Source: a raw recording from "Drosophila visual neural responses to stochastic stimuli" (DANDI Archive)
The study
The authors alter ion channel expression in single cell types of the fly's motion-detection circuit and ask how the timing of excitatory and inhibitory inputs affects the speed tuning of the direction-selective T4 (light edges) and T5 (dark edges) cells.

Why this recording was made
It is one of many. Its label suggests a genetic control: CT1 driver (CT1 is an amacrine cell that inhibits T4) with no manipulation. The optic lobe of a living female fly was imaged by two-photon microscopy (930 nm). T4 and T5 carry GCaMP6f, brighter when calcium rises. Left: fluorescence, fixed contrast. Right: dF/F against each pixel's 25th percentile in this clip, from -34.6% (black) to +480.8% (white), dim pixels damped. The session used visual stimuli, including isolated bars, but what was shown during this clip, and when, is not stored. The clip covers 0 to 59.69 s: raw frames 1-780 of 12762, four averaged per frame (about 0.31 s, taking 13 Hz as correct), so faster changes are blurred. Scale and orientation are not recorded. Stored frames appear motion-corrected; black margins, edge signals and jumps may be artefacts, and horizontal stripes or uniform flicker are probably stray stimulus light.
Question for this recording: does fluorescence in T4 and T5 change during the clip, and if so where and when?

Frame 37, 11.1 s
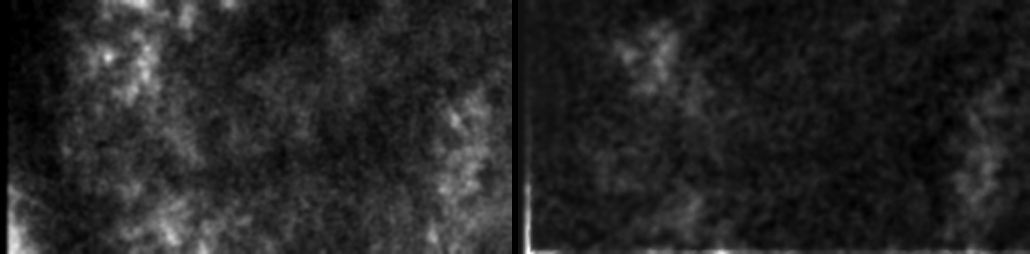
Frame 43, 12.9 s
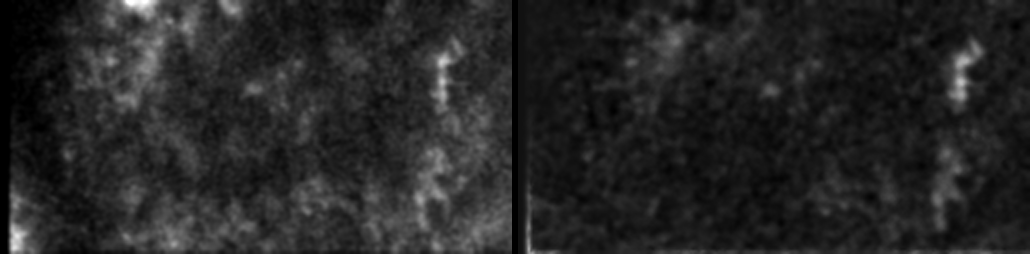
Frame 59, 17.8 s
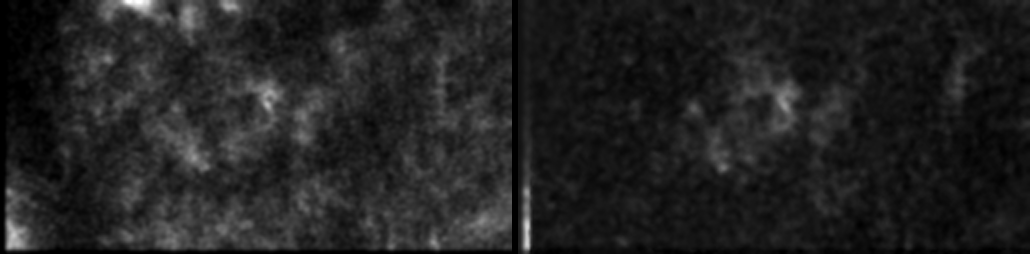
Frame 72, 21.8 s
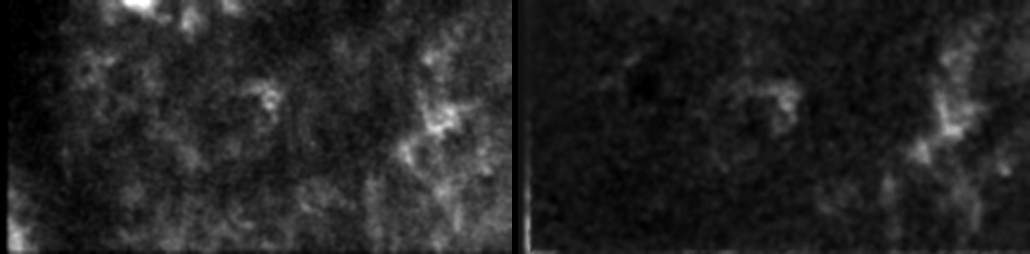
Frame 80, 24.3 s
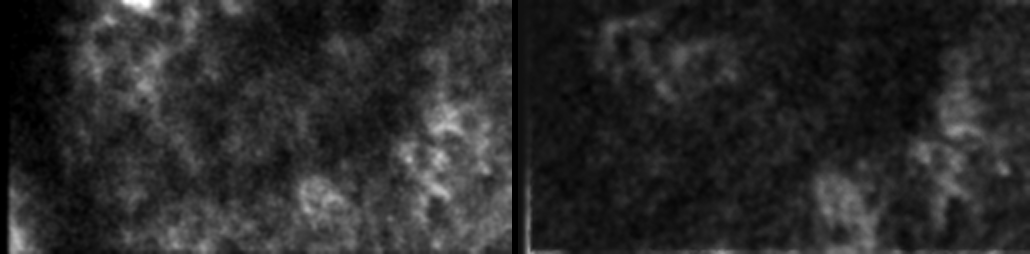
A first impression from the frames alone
Responses may follow a two-by-two pattern: sweep direction changes every second epoch, while late activity appears in alternate epochs. Frames: epochs begin near 9.2, 21.5, 33 and 45.2 s. The first two contain lower-border sweeps toward the far side, the next two contain sweeps away from it. After the first and third epochs, T4/T5 activity continues for most of the 12 s: the central core responds at 17.5-22.5 and 40.6-44 s, and the sharp far-side chain flashes at similar delays (about 3.7, 8-9 and 11.4 s after onset). After the second and fourth epochs the tissue goes quiet (26-32 and 49-57 s). The opening lull also falls about 48 s before the last one. Inference: two stimulus factors may be crossed, direction with polarity, speed or bar type. Each sweep takes only about 2 s, so one edge passage does not explain the late activity. Only one cycle is visible, so the pattern could be chance.

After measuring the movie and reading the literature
Responses follow a back-and-forth, light-dark edge sequence
In five of six flies (one of them less cleanly) motion-detecting neurons show a wave of activity every 12 seconds, two one way and then two the other, probably as light and dark edges cross the screen, and in this fly some fine patches stay brighter after one kind of edge and others after the other kind.

What could not be tested comes first: the clip stores no stimulus log, covers one cycle, and mixes T4 with T5. Light or dark edges, and the cause of late activity, are therefore inferred.

T4 and T5 report moving light and dark edges. The first reader suspected two crossed stimulus factors. Across flies the first is firm. Fluorescence rises near 9, 21.5, 33, 45 and 57 s, and a wave of activity runs one way through the tissue in epochs 1 and 2 and back in 3 and 4. All four signs hold in 4 of 6 movies, three in a fifth that drifts, while a dim sixth is unreadable. Chance is not a serious explanation; a shared stimulus script is.

The second factor is probably polarity. Dim pixels carry a glow that climbs in epochs 1 and 3 and falls in 2 and 4, in step in five of six movies. In the main movie it appears in a nearly tissue-free corner. I read it as stray screen light, accidentally recording whether an edge left the screen bright or dark. With unbiased bins it looks additive in four movies and not in two. The fifth epoch lacks the horizontal sweep in five of six, as a switch to vertical motion would, but one fly shows one. Opening T4/T5 sessions with such edges is common practice.

The late activity needs correcting. Some is the glow. With broad background removed, the core and one far-side chain are active late only in epochs 1 and 3, but a neighbouring chain does the reverse, 37-61% above its lowest level in the opening and epochs 2 and 4. So the tissue is not simply quiet. Counting patches without choosing regions gives 11 and 13 of opposite sign, against none or one for wrong pairings. Shift is small and the stable texture does not change with epoch type, so movement or focus is unlikely, though one plane cannot exclude it.

This part is much less general. One other fly shows it clearly, two doubtfully, and two not at all. In the second clear fly no dark patch matches the opening, and some are transients. A sustained luminance signal is thus only one reading; an edge still crossing distant parts of the screen is a strong rival. Slow luminance drive is known in T4/T5 inputs. The source paper could not be opened.

Most of the finding is the stimulus script. What is left is the pair of neighbouring chains with opposite states, worth folding against the log over the full recording.

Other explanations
(a) Chance over one cycle: about 1% for sweeps and epochs; about 10% for late patches in the main movie (wrong pairings give 0-1 patches, a check, but two other flies show none).
(b) Direction crossed with speed or bar type: about 10-15%. A narrow bar should not leave a lasting glow of alternating sign; needs the log.
(c) All late alternation is stray light: rejected for local patches, which go both ways after removal of broad background; likely for much of the diffuse part.
(d) Focus or movement tied to screen brightness: about 10% in the main movie (small shift; unaltered stable texture), but not excluded, as only one plane was imaged. In other5 it is likely: shifts up to 8.8 px.
(e) Delayed responses to the same edge elsewhere on the screen: about 30%. For it: core peaks about 9.3 and 8 s after onset, flashing far-side chain, and transient dark patches in other6. Against it: the dark chain's plateau of roughly 7-8 s.
(f) Spontaneous activity: possible for the late patch of other2, seen only in epoch 2.

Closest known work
NEAREST, PMC13211874 (opened). Same: T4/T5 recordings always started with ON and OFF edges in four directions to find the cells, and T4/T5 calcium was recorded to full-field light and dark flashes. Differs: other laboratory, 20 deg/s, pseudorandom order, 5 s flashes quantified by peaks. What is left as new: neighbouring patches with opposite calcium levels lasting several seconds after edges; I did not find this in the passages read, which is not proof of absence.
PMC8371135 (opened). Same: Tm9, a T5 input, responds in a sustained way to full-field OFF, and calcium baseline can hide decrements. Differs: input cells.
PMC6338461 (opened). Same: Mi9, Mi4 and Tm9 described as slow, sustained inputs. Differs: anatomy.
PMC7515906 (opened). Same: stimulus light can bleed into the detectors. Differs: method paper.
PMC5582866 (search result only, not opened): T4 responds to moving ON, T5 to OFF, four directions.

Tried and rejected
Measurements that went against me: (1) binning the glow by dark-epoch brightness was biased because the same frames entered the difference; unbiased bins keep an additive look in main, other2, other3 and other6 but not other4 and other5 (intercepts -20 and -40 in other5). (2) Dark patches resemble the opening in 7 of 13 (main), 1 of 8 (other5) and 0 of 7 (other6). (3) Other6 has a fifth-epoch sweep. (4) Other2 and other3 have no alternating patches; other2's late event is in epoch 2. (5) In other2 and other3 raw like-epoch map correlation does not both exceed unlike (0.94/0.78 against 0.87; 0.91/0.87 against 0.89). (6) Peak-time rank correlation over the whole lower half gave 0.41 and -0.25 for main epochs 1-2; replaced by a narrower band and line fitting. Median-based hot-pixel counts missed visible sustained patches and were replaced. PMC6828693, guessed from memory, was unrelated.
Processing: averaging four frames blurs events under 0.3 s and cannot create 12 or 24 s structure. The dF/F baseline comes from this clip, so I used the fluorescence panel. Motion correction and border fill could make edge signals; I cropped borders. One plane cannot exclude focus change. The 60 s excerpt gives one cycle, the main limit.

